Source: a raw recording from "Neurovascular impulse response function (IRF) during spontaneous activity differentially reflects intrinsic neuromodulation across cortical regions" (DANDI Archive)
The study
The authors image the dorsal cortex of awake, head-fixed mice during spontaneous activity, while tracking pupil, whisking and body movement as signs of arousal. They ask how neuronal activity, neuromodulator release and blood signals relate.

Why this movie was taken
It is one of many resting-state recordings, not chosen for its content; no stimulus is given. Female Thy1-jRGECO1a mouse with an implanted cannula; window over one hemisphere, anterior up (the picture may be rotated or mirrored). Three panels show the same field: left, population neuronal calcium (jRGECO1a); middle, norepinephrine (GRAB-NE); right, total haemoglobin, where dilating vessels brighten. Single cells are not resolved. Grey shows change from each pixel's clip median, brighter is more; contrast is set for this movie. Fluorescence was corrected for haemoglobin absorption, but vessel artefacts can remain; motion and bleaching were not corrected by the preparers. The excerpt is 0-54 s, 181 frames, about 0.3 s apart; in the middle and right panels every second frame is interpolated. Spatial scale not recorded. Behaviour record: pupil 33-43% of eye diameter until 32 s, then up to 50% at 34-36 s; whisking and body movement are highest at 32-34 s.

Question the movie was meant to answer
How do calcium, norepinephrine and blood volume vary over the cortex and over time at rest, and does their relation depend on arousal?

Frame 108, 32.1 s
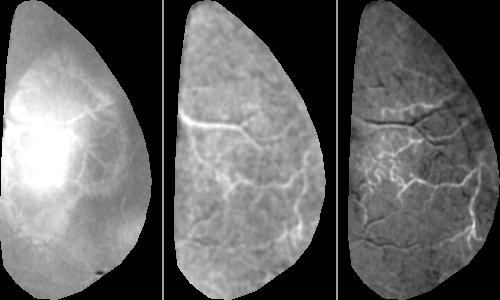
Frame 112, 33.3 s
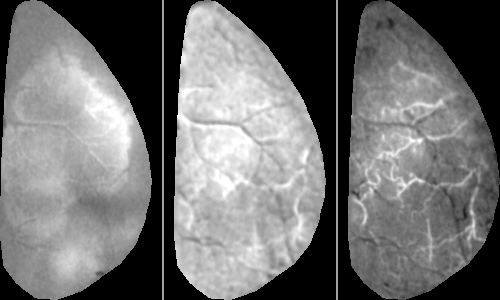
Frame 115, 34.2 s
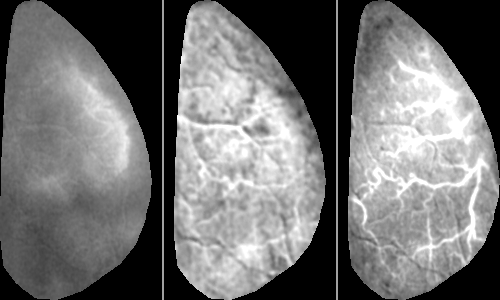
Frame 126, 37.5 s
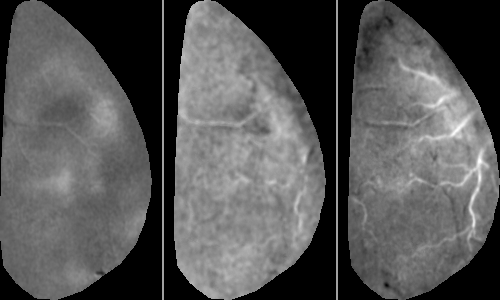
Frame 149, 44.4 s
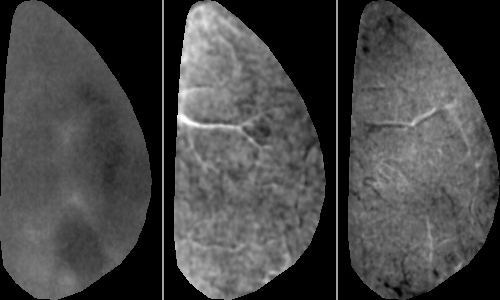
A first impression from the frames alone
After arousal, frontomedial cortex keeps raised GRAB-NE with lowered blood volume, opposite to lateral cortex. Seen: while central and lateral arterioles fill at 34.2 s, the frontal pole stays dark in haemoglobin. Patchy frontomedial haemoglobin deficits recur at 37.5, 38.4, 39.9, 41.4, 43.2 and 44.4 s. GRAB-NE is higher frontomedially than laterally at 38.4, 41.4 and 44.4 s and evens out by about 47.7 s. Established: norepinephrine can constrict cortical vessels, while local activity dilates them. Inference: this region, with little calcium activity to drive dilation, may be where adrenergic constriction is unmasked. The notes looked for it only in active lateral cortex. Main alternative: undercorrected absorption brightens GRAB-NE where blood is low, and brain displacement near the frontal edge could mimic both signals.

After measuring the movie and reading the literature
Frontal cortex gains less blood volume during arousal
In four of four mice with an arousal episode, blood volume at the front of the brain fell behind the central cortex, as others have already reported; the matching excess of norepinephrine seen at the front cannot be trusted, because a sensor that cannot detect norepinephrine shows a similar, though smaller, opposite pattern.

The tests that would settle the cause, namely adrenergic block, many arousal events and a matched inert sensor, could not be run. What follows is one episode in each of four mice.

Seen: with arousal, blood volume at the front of the cortex falls behind central cortex, beyond its own pre-arousal range, in 4 of 4 arousal clips, and not in 2 of 2 low-arousal clips of the main mouse. It falls behind lateral cortex in 3 of 4. An actual fall below the pre-arousal range is clear in only 1 of 4, the mutant-sensor mouse, and marginal in the other three, the main movie included (-0.77 vs -0.65 uM). In the main movie the pole first fills (+1.28 uM at 33.6-35.4 s) and dips only at 40.5-46.2 s (-0.5). The dip is diffuse and mostly not motion, though dark pole spots also appear outside arousal.

The reader's premise that frontal cortex is quiet fails here: frontal calcium equals central (2.75 vs 2.73%) with under half the blood response. That mismatch is in print. Locomotion raises frontal spiking with no rise or a fall in frontal blood volume (PMC6893036). Frontomedial haemodynamics correlate negatively with pupil while voltage correlates positively, with norepinephrine constriction proposed (PMC11209646).

The norepinephrine half is weaker. GRAB is nearly uniform until 40.5 s. Then lateral GRAB drops below baseline (-0.69%) while front (+0.61) and posterior (+0.38) remain up. The map is the inverse of where blood had been high just before (r -0.87). The one mutant-sensor mouse, which should show nothing, shows the same opposition in both hemispheres (r -0.90, -0.94) at the same slope. A low-arousal clip shows it too (-0.77), and other2 shows the reverse (+0.47). Inert GFP is known to mimic GRAB signals (PMC12119086).

Against a pure artefact: the main contrast (1.23%) is three times the mutant's (0.41-0.43), and its 6-s lag does not fit an instantaneous leak. But neither other NE-sensor arousal mouse exceeds the mutant (0.08; 0.33-0.40%), and the main opposition is not significant against circular shifts. A slow oxygenation or autofluorescence term is inferred, not shown.

Constriction is neither shown nor excluded: a cortex-wide GRAB term helps in front with a negative weight (R2 0.13 to 0.35), but on one event. Redistribution or venous effects would also fit.

Verdict: the frontal lag is real and already known; the dip below baseline is marginal here; the GRAB opposition is not evidence for its cause. The source paper was not readable beyond its abstract, which already reports region- and norepinephrine-dependent coupling.

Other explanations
Adrenergic constriction unmasked in front. For: adding cortex-wide GRAB raises front R2 from 0.13 to 0.35 with a negative weight (-0.77), positive in lateral (0.41) and central (0.57) cortex. Against: one event, the slowest NE kernel tested wins, any slow post-arousal variable fits; the calcium-silence premise is false here; absolute dip marginal in 3 of 4 clips. About 25%; untested.

True frontomedial retention of NE. For: contrast three times the mutant's. Against: in the other two NE-sensor arousal mice the front-lateral GRAB change is 0.08 (other2) and 0.33-0.40% (other3), no more than the mutant's 0.41-0.43; posterior GRAB is also raised; mostly a lateral undershoot. About 15%.

Surround or systemic redistribution, venous or dural space-saving. For: posterior HbT also ends below its pre-arousal mean in other2, other3 left and both mutant hemispheres; an early vein decrease is published. Against: in the main movie posterior rises (+0.74) while front falls, and the dip is late and diffuse. About 35%, may coexist.

Rigid brain shift. For: strong vessel relief, mobile pole spots. Against: motion predicts +0.4, not -0.9, for the HbT difference; the dip survives erosion. About 10% as sole cause.

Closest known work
Nearest: PMC11209646 (opened in passages). Same: with pupil and orofacial movement, frontomedial/M2 voltage is positively and haemodynamics negatively correlated; sensory cortex positive for both; NE vasoconstriction proposed. Differs: voltage indicator, correlations over many trials, no NE sensor.

PMC6893036 (opened). Same: locomotion raises blood volume in forelimb/hindlimb cortex, with a small decrease or no change in frontal cortex despite raised spiking and gamma. Differs: locomotion, no NE. It cites Huo, Smith and Drew 2014, not opened.

PMC12119086 (opened in passages). Same: inert GFP reproduces a large fraction of GRAB responses including GRAB-NE, and varies over dorsal cortex. Differs: mainly two-photon.

PMC11931294 (opened in passages): early HbT fall in draining and meningeal veins with locomotion. Differs: venous, early.

PMC12516802: seen as a search result, not opened.

Left as new: only simultaneous GRAB-NE at the frontal dip, and that measurement is confounded.

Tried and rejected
- 'Frontal pole stays dark while arterioles fill': rejected; +1.28 uM at 33.6-35.4 s.
- 'Little calcium activity in front': rejected for the main movie; equal to central.
- My own earlier claim that frontal HbT clearly falls below baseline in 3 of 3 other movies: narrowed; clear in 1, marginal in 2.
- Motion alone: rejected as full cause.
- Instantaneous HbT leak alone: rejected as full cause of the GRAB gap.
- Calcium plus HbT regression of the GRAB gap: R2 0.31, residual +0.60% at 40.5-46.2 s.
- Main-movie GRAB/HbT opposition as a statistical result: not significant against circular shifts (0.06).
- First run on the other movies failed on a panel width and was repeated.
- A guessed PMC id for Huo 2014 was unavailable.

Processing: per-pixel clip-median subtraction makes 'below baseline' depend on the excerpt, so a check re-referenced to pre-arousal means. Interpolation, smoothing and one-hemisphere cropping cannot create the regional HbT difference. The authors' haemoglobin correction can create the GRAB contrast.

